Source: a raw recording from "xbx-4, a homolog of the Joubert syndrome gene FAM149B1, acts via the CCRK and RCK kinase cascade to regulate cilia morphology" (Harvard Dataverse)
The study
The authors study XBX-4, the worm homolog of the Joubert syndrome protein FAM149B1, in sensory cilia. The deposit holds time-lapse movies of GFP-tagged XBX-4 in amphid (head), phasmid (tail) and AWA cilia, in wild type and in dyf-18 mutants (DYF-18 is the worm CCRK kinase), with kymographs and particle velocities.

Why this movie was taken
It is one of many recordings collected to make kymographs of XBX-4 in cilia; recordings filed as not moving or discarded were also deposited, and which group this one belongs to is not stated. It shows the head of a live dyf-18 mutant, imaged at the amphid cilia. Grey is GFP::XBX-4 from the xbx-4 promoter (promoter and tag order inferred from the file name); dendrites and autofluorescence may also appear. Single plane, one channel, 512 x 512 px, 0.133 µm per pixel, 269 frames 0.301 s apart (0 to 80.6 s). No stimulus is recorded; age, immobilisation and orientation are unknown. Smoothed, gamma 0.5, no bleach correction; bright spots may clip. The stack was probably motion-aligned, so shifting black edges and whole-image jumps or rotations can be artefacts.

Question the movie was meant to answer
Where is GFP::XBX-4 in dyf-18 mutant amphid cilia, and do any particles move along them?

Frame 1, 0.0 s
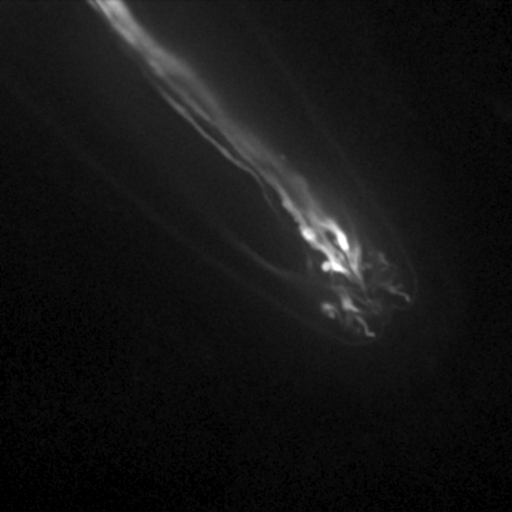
This is the worm's amphid, one of a pair of head sense organs. Its neurons send dendrites from cell bodies near the nerve ring to the nose, where each ends in one or two cilia. Most of these cilia reach the outside through a glial channel, while others, such as AWA's, end within the sheath glia. In normal cilia, kinesin-2 motors (kinesin-II and OSM-3) carry IFT trains toward the tip and dynein-2 brings them back. DYF-18/CCRK is known to help regulate ciliary length and IFT, probably partly through the MAK-family kinase DYF-5. Here the question is where XBX-4 sits without DYF-18, and whether it moves as particles.

GFP::XBX-4 fills the dendrite bundle fairly evenly, suggesting a large soluble or dispersed pool. It is much brighter in several rounded swellings just behind the nose, probably dendritic endings and ciliary bases, perhaps extending into proximal cilia. Without a base marker, overexpression, overlapping neurites and true build-up at the base cannot be separated. Fainter strands taper forward from these swellings, so some protein probably enters cilia. Thin, crooked processes nearer the nose surface may be misshapen amphid cilia or cilia of neighbouring labial or cephalic neurons. One frame cannot show transport.

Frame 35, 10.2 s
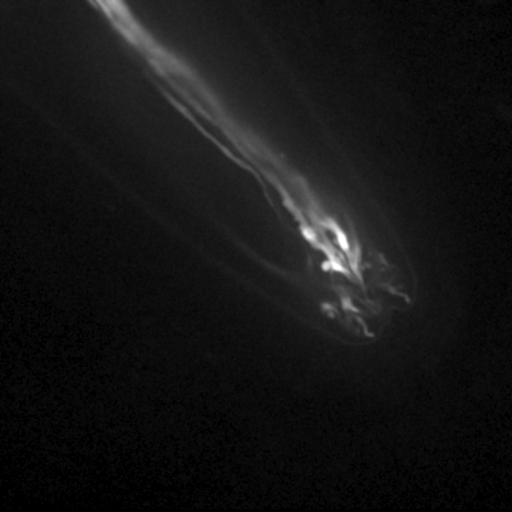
The sensory endings hold GFP::XBX-4 in an essentially unchanged pattern over these 10 s. The same rounded swellings behind the nose stay brightest, the dendrites stay evenly filled, and no patch of protein visibly advances into or retreats from the strands ahead of them. The swellings therefore contain either a retained pool or one whose entry and exit balance; steady brightness cannot tell these apart.

The crooked processes near the nose surface keep their kinks, so these bends are stable shapes rather than movement, as expected of non-motile sensory cilia. A small spot beside the dendrite bundle also stays put, so it is not a travelling particle.

This does not rule out IFT. In normal worm amphid cilia, trains travel at roughly 0.5 to 1.3 µm/s and could cross a cilium of several micrometres within this interval, leaving its average brightness unchanged. Weak particles could also be hidden by the diffuse pool and overlapping cilia.

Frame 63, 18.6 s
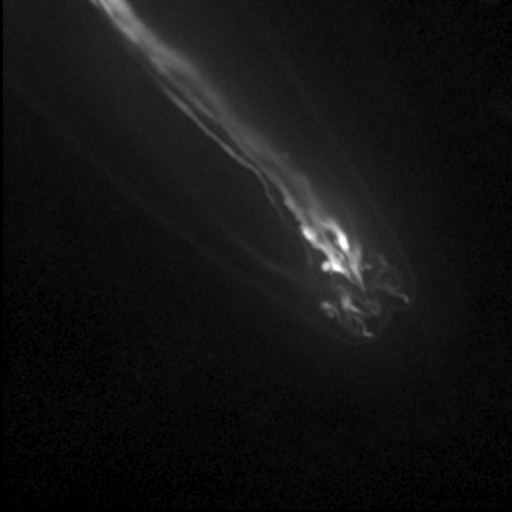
The dyf-18 mutant endings still hold GFP::XBX-4 in the same places. The swellings behind the nose remain brightest, the dendrites show no moving packets, and no spot can be followed along the strands ahead of the swellings. Over nearly 19 s the swellings have neither visibly emptied into the cilia nor grown, so any exchange with the dendrites or cilia is balanced or too small to see.

The nose tissue, however, rocks slightly. At about 14 to 17 s the processes at the nose surface swing sideways by a few tenths of a micrometre and dim by roughly a third, then swing back and partly brighten again by 18.6 s. Dimming that reverses within a few seconds, while the swellings keep their brightness, fits the nose tilting out of focus and back better than XBX-4 leaving these cilia or the cilia changing length; these worm sensory cilia also lack the machinery to beat. The small spot beside the dendrites fades more steadily, as bleaching or slow defocus would predict. Fast, weak IFT particles remain possible.

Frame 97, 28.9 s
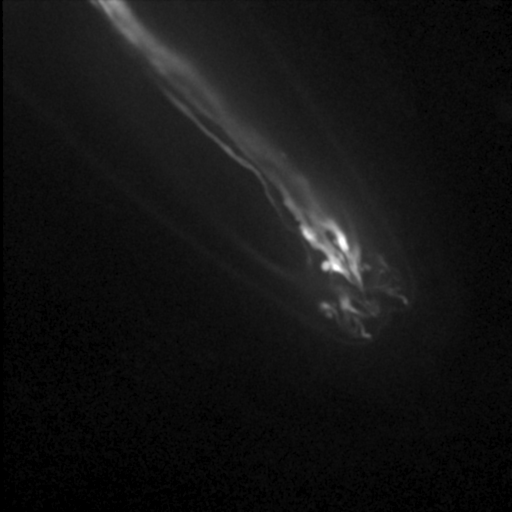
The dyf-18 endings keep GFP::XBX-4 where it was, with no visible net redistribution over these 10 s. The swellings behind the nose remain the brightest sites, their outlines hold, and no spot can be followed into the tapering strands or along the dendrites.

The dendrites and the thin processes near the nose dim slightly, and the swellings dim too instead of brightening to match. That argues against a sizeable shift of XBX-4 from dendrite to ciliary base and fits gradual bleaching better, perhaps with a little defocus. Between about 26 and 29 s the converging strands and nose processes also turn sideways by one to two degrees and begin to swing back, so the nose tissue is still rocking a little.

One slender neurite runs beside the main bundle and keeps its bend and even filling, without travelling beads. Its last few micrometres are faint but turn in toward the bundle just behind the rearmost swelling; they probably lie partly out of focus, so its ending cannot be assigned. The pattern supports a stable or balanced pool, but weak, fast trains would still need a kymograph to exclude.

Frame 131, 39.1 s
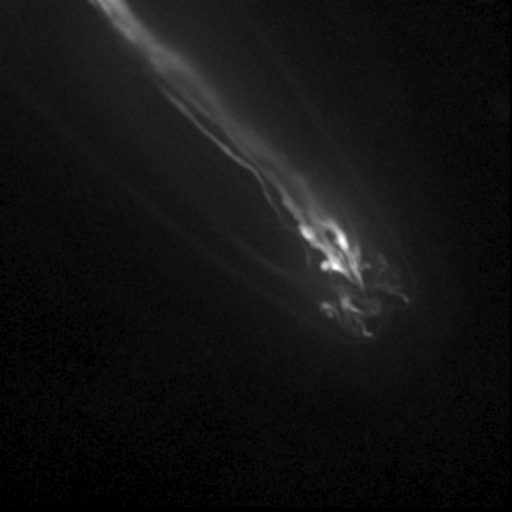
The dyf-18 endings still show no net movement of GFP::XBX-4, now over 39 s. The swellings behind the nose keep their shapes and relative brightness, and the strands converging ahead of them neither fill nor empty. No spot can be followed along these strands or the dendrites. A standing pool in these endings, or one with balanced exchange, remains the simplest reading. Slow bulk build-up looks less likely, although gradual bleaching could mask a small gain.

The inward turn at the end of the slender neurite now stands out more clearly, although the dendrites do not brighten. Its angle and position have not changed, so this part is probably coming into focus rather than bending or gaining XBX-4. It reaches the edge of the bundle just behind the rearmost swelling and may end there, though overlap could give the same appearance.

The crooked processes near the nose swing back by about a degree early in the interval and then stay almost still, keeping their bends, so they show no visible growth or shortening. Individual weak IFT trains passing through the bright, overlapping strands are still not excluded.

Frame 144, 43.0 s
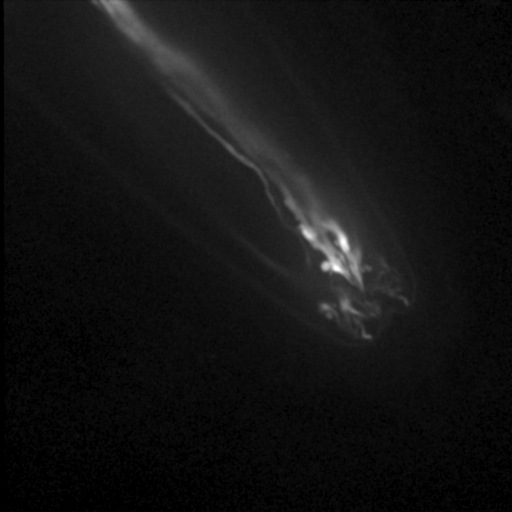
The dyf-18 endings still hold GFP::XBX-4 in the same swellings and converging strands, with no spot that can be followed along them or the dendrites. What changes here is mechanical: the head tissue begins to rock. From about 41 s the converging strands and the processes at the nose surface swing sideways around the swellings by roughly one to two degrees, and the dendrites turn the same way by about half a degree. Parts farther from the swellings therefore shift by a few tenths of a micrometre. The nose turning more than the dendrites suggests a slight bend of the nose on top of a small head rotation, perhaps muscle-driven. Because the frames were probably aligned, which part moved in the worm cannot be settled, and tilt could contribute.

The slender neurite is carried sideways with the dendrites, closing part of its gap to the bundle. Its bend deepens at most slightly and its filling stays even, so this is neither a cargo packet nor clear evidence of buckling. Such shifts could smear or mimic tracks in a kymograph, so the lack of visible transport remains weak evidence against sparse IFT.

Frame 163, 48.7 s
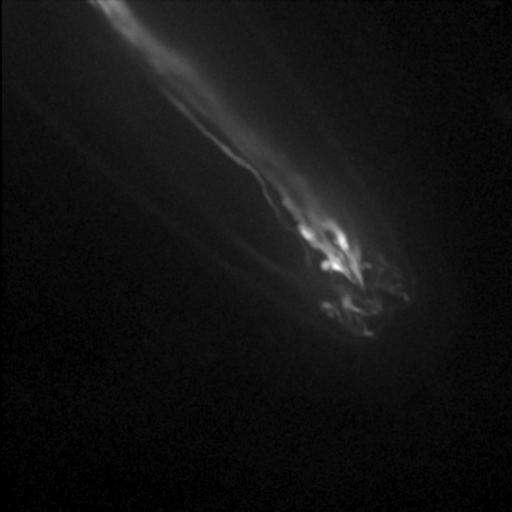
The dyf-18 endings still hold GFP::XBX-4 in the same swellings and converging strands, with no spot that can be followed along them or the dendrites. The main change is again mechanical, and it reverses. The sideways swing of the nose peaks at about 45 s, then the processes at the nose surface return by roughly 0.6 µm, mostly across the nose rather than toward the swellings, and the dendrites turn back with them. By 48.7 s nearly all of the swing is undone. A brief rocking or bending of the head that relaxes within a few seconds explains this well, although tilt or frame alignment could contribute.

The slender neurite moves back as well and keeps the same bend of about 30 degrees that it had before the swing, so the bend is probably its resting shape.

A faint thread, present throughout this interval, continues forward beside the rearmost swelling. It could be the neurite's distal part, perhaps its cilium, or else a separate overlapping process. If it is a continuation, this ending holds far less XBX-4 than its neighbours, or lies partly out of focus.

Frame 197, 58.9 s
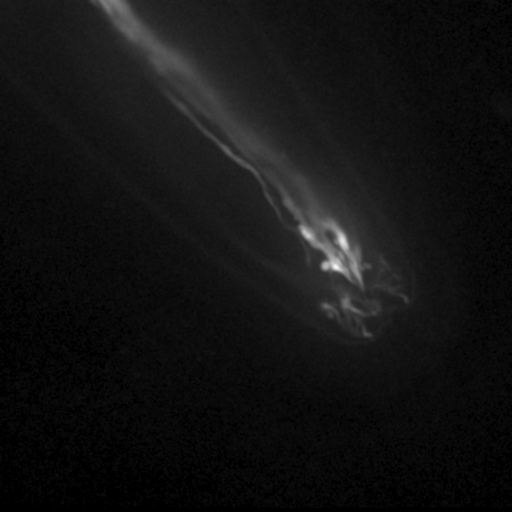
The dyf-18 endings still hold GFP::XBX-4 in the same swellings and converging strands. No spot can be followed along them or the dendrites, and the processes at the nose surface keep essentially the same crooked shapes. Nearly a minute without visible net redistribution fits a retained or balanced pool, although sparse, weak IFT trains could still be missed.

The head tissue keeps rocking gently. The dendrites turn by about a degree and largely return, and the nose processes swing about a degree toward the end of the interval. One arched strand at the nose surface becomes more continuous while its neighbours fade, probably because the tissue is also drifting slowly through focus.

The slender neurite keeps its bend of about 30 degrees, its filling stays even, and no bead moves through it. Its last few micrometres meet the edge of the bundle at the rearmost swelling, so it may end there. The faint thread ahead persists and could be its continuation, a process leaving that swelling, or a separate overlapping neurite. I therefore cannot say that this ending holds little XBX-4.

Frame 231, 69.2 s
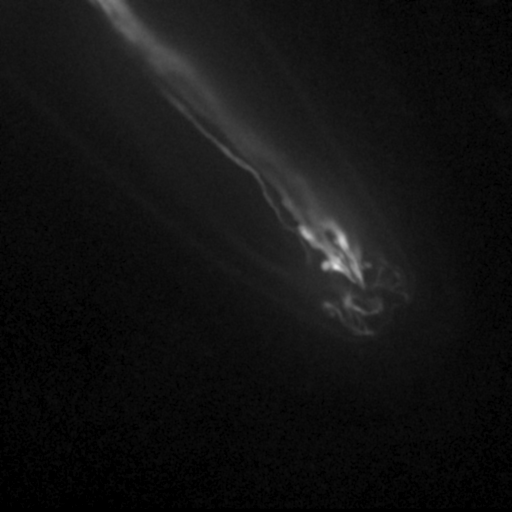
The dyf-18 endings still hold GFP::XBX-4 in the same swellings and converging strands, and no spot can be followed along them or the dendrites. With no visible net redistribution over nearly 70 s, a retained or balanced pool remains the best reading; sparse, weak trains could still be hidden.

The processes at the nose surface change little until about 68 s, then change abruptly within roughly a second. The bright ends of the two foremost processes lose about a third of their remaining signal, a curved strand beside one of them becomes easier to trace, and the group shifts a few tenths of a micrometre, mostly sideways. Neighbouring processes fading and sharpening together this fast fit the nose tilting through the focal plane. It is far too quick for cilia to grow or shorten, and the swellings show no matching gain that would suggest XBX-4 moving between compartments.

The slender neurite keeps its bend and stays in contact with the edge of the bundle at the rearmost swelling. The faint thread ahead also persists, so where this neurite ends remains unresolved.

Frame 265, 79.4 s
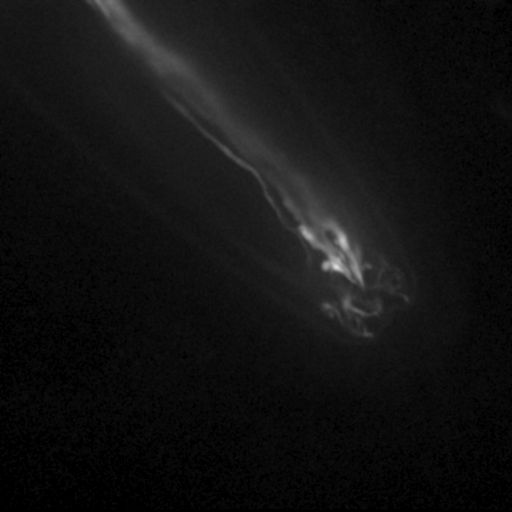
The dyf-18 endings finish much as they began: GFP::XBX-4 stays concentrated in the swellings and converging strands, and no spot can be followed along them or the dendrites. The swellings remain by far the brightest sites. Nearly 80 s of stability favours a retained pool, or one with balanced exchange, over slow net filling or emptying. It does not show that XBX-4 is immobile, because sparse trains could be hidden by the bright overlap, and without wild type the pattern cannot be attributed to loss of DYF-18.

At the nose surface, the dimmed tips stay faint until about 71 s and then recover much of their signal by 73 to 74 s, while some strands that had sharpened blur again. A loss that lasts about four seconds and then largely reverses strengthens the case for tissue tilting out of focus and back rather than protein moving between cilia or cilia changing length.

The slender neurite keeps its bend and even filling. The faint thread ahead also persists, leaving its true ending unresolved.

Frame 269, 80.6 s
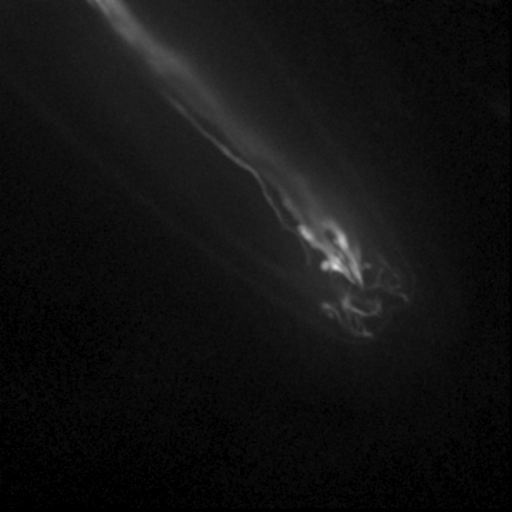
The dyf-18 endings do not visibly redistribute GFP::XBX-4 in this last 1.2 s. The swellings and converging strands keep their shapes and relative brightness. At normal amphid IFT speeds, a train would advance about 0.6 to 1.6 µm in this time, enough to see if it were bright and isolated. No such spot can be followed, which argues against prominent, well-separated trains here but not against faint ones hidden in the overlap.

Fine strands at the nose change only by a few per cent in sharpness from frame to frame, within the small jitter seen through much of the movie. This is much weaker and shorter than the dimming at 69 to 73 s, so that earlier episode was probably a real tilt of the nose rather than jitter.

The slender neurite keeps its bend. The movie ends with a stable or balanced XBX-4 pool and no demonstrable particle movement.

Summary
Amphid neurons extend dendrites to the nose, where non-motile cilia are built and maintained by kinesin-2 and dynein-2 transport. DYF-18/CCRK acts upstream of the kinase DYF-5 to restrict cilia length, and its loss elongates cilia (PMC9391949). In this dyf-18 mutant, GFP::XBX-4 fills the dendrites and is brightest in rounded swellings behind the nose, probably dendritic endings and ciliary bases. Dimmer strands converge ahead of them and are probably cilia. This pattern lasts from 0 to 80.6 s. The signal falls gradually by about 40 to 60% in swellings and dendrites, without matching gain elsewhere, as bleaching with some defocus would predict.

The visible changes are mechanical and mostly reversible. The nose repeatedly swings sideways around the swellings by one to four degrees, most strongly at 42 to 47 s, and returns. Its crooked surface processes dim for a few seconds at 14 to 17 s and again at 69 to 73 s, then recover much of their signal; this is too fast for cilia to shorten and regrow, so the nose is probably tilting through focus. A slender neurite beside the bundle keeps a bend of about 30 degrees throughout; its end becomes clearer, probably by coming into focus. Steady relative brightness fits either a retained XBX-4 pool or balanced exchange.

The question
The movie answers partly. It clearly shows where most GFP::XBX-4 is: the dendrites and, most strongly, the swellings behind the nose, with less in the converging strands (0.0, 28.9, 43.0, 69.2 and 80.6 s). Some XBX-4 therefore probably enters dyf-18 cilia, but without a base or axoneme marker the ciliary boundary is a guess. No particle could be followed along any strand, and kymographs over the full 80 s show no directional tracks in the converging strands, the nose processes, the dendrites or the slender neurite. Simulated particles about 10% brighter than the converging strands would have been detected, whereas fainter ones could be missed. The same analysis finds particles moving toward the tip at about 0.4 µm/s in one of two wild-type movies of the deposit, but none in the other, so their absence from one dyf-18 movie does not show that transport is lost. In those wild-type movies the ciliary region is about as bright as the dendrites or up to 1.5 times brighter, against roughly five times or more in this and three other dyf-18 movies. That hints at build-up at the endings in the mutant, but so few worms in single planes cannot establish it.

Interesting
1. The bright swellings are staggered, the rearmost sitting several micrometres behind the others. Bases may be misplaced in some neurons, or different cell types may end at different depths. That they are staggered in this view is fairly certain; the cause is not. Test with a transition-zone marker and single-neuron promoters in wild type, mutant and rescue.

2. The nose-surface processes are curved and crooked, and one arched strand grows clearer as the movie proceeds. Similar crooked processes appear in three other dyf-18 movies, while the processes in the two wild-type movies are mostly straighter. They may be misshapen amphid cilia or neighbouring labial or cephalic cilia. Confidence in their shape is moderate; confidence in their identity is low. Test with cell-specific membrane markers, z-stacks and electron microscopy.

3. The slender neurite turns inward and meets the bundle at the rearmost swelling, and a faint thread continues ahead of it. It may end there, or its cilium may be the thread and hold little XBX-4. Confidence that the bend is a stable shape is fairly high; confidence in where the neurite ends is low. Test with volumetric imaging of a single labelled neuron together with XBX-4 and a base marker, in both genotypes.

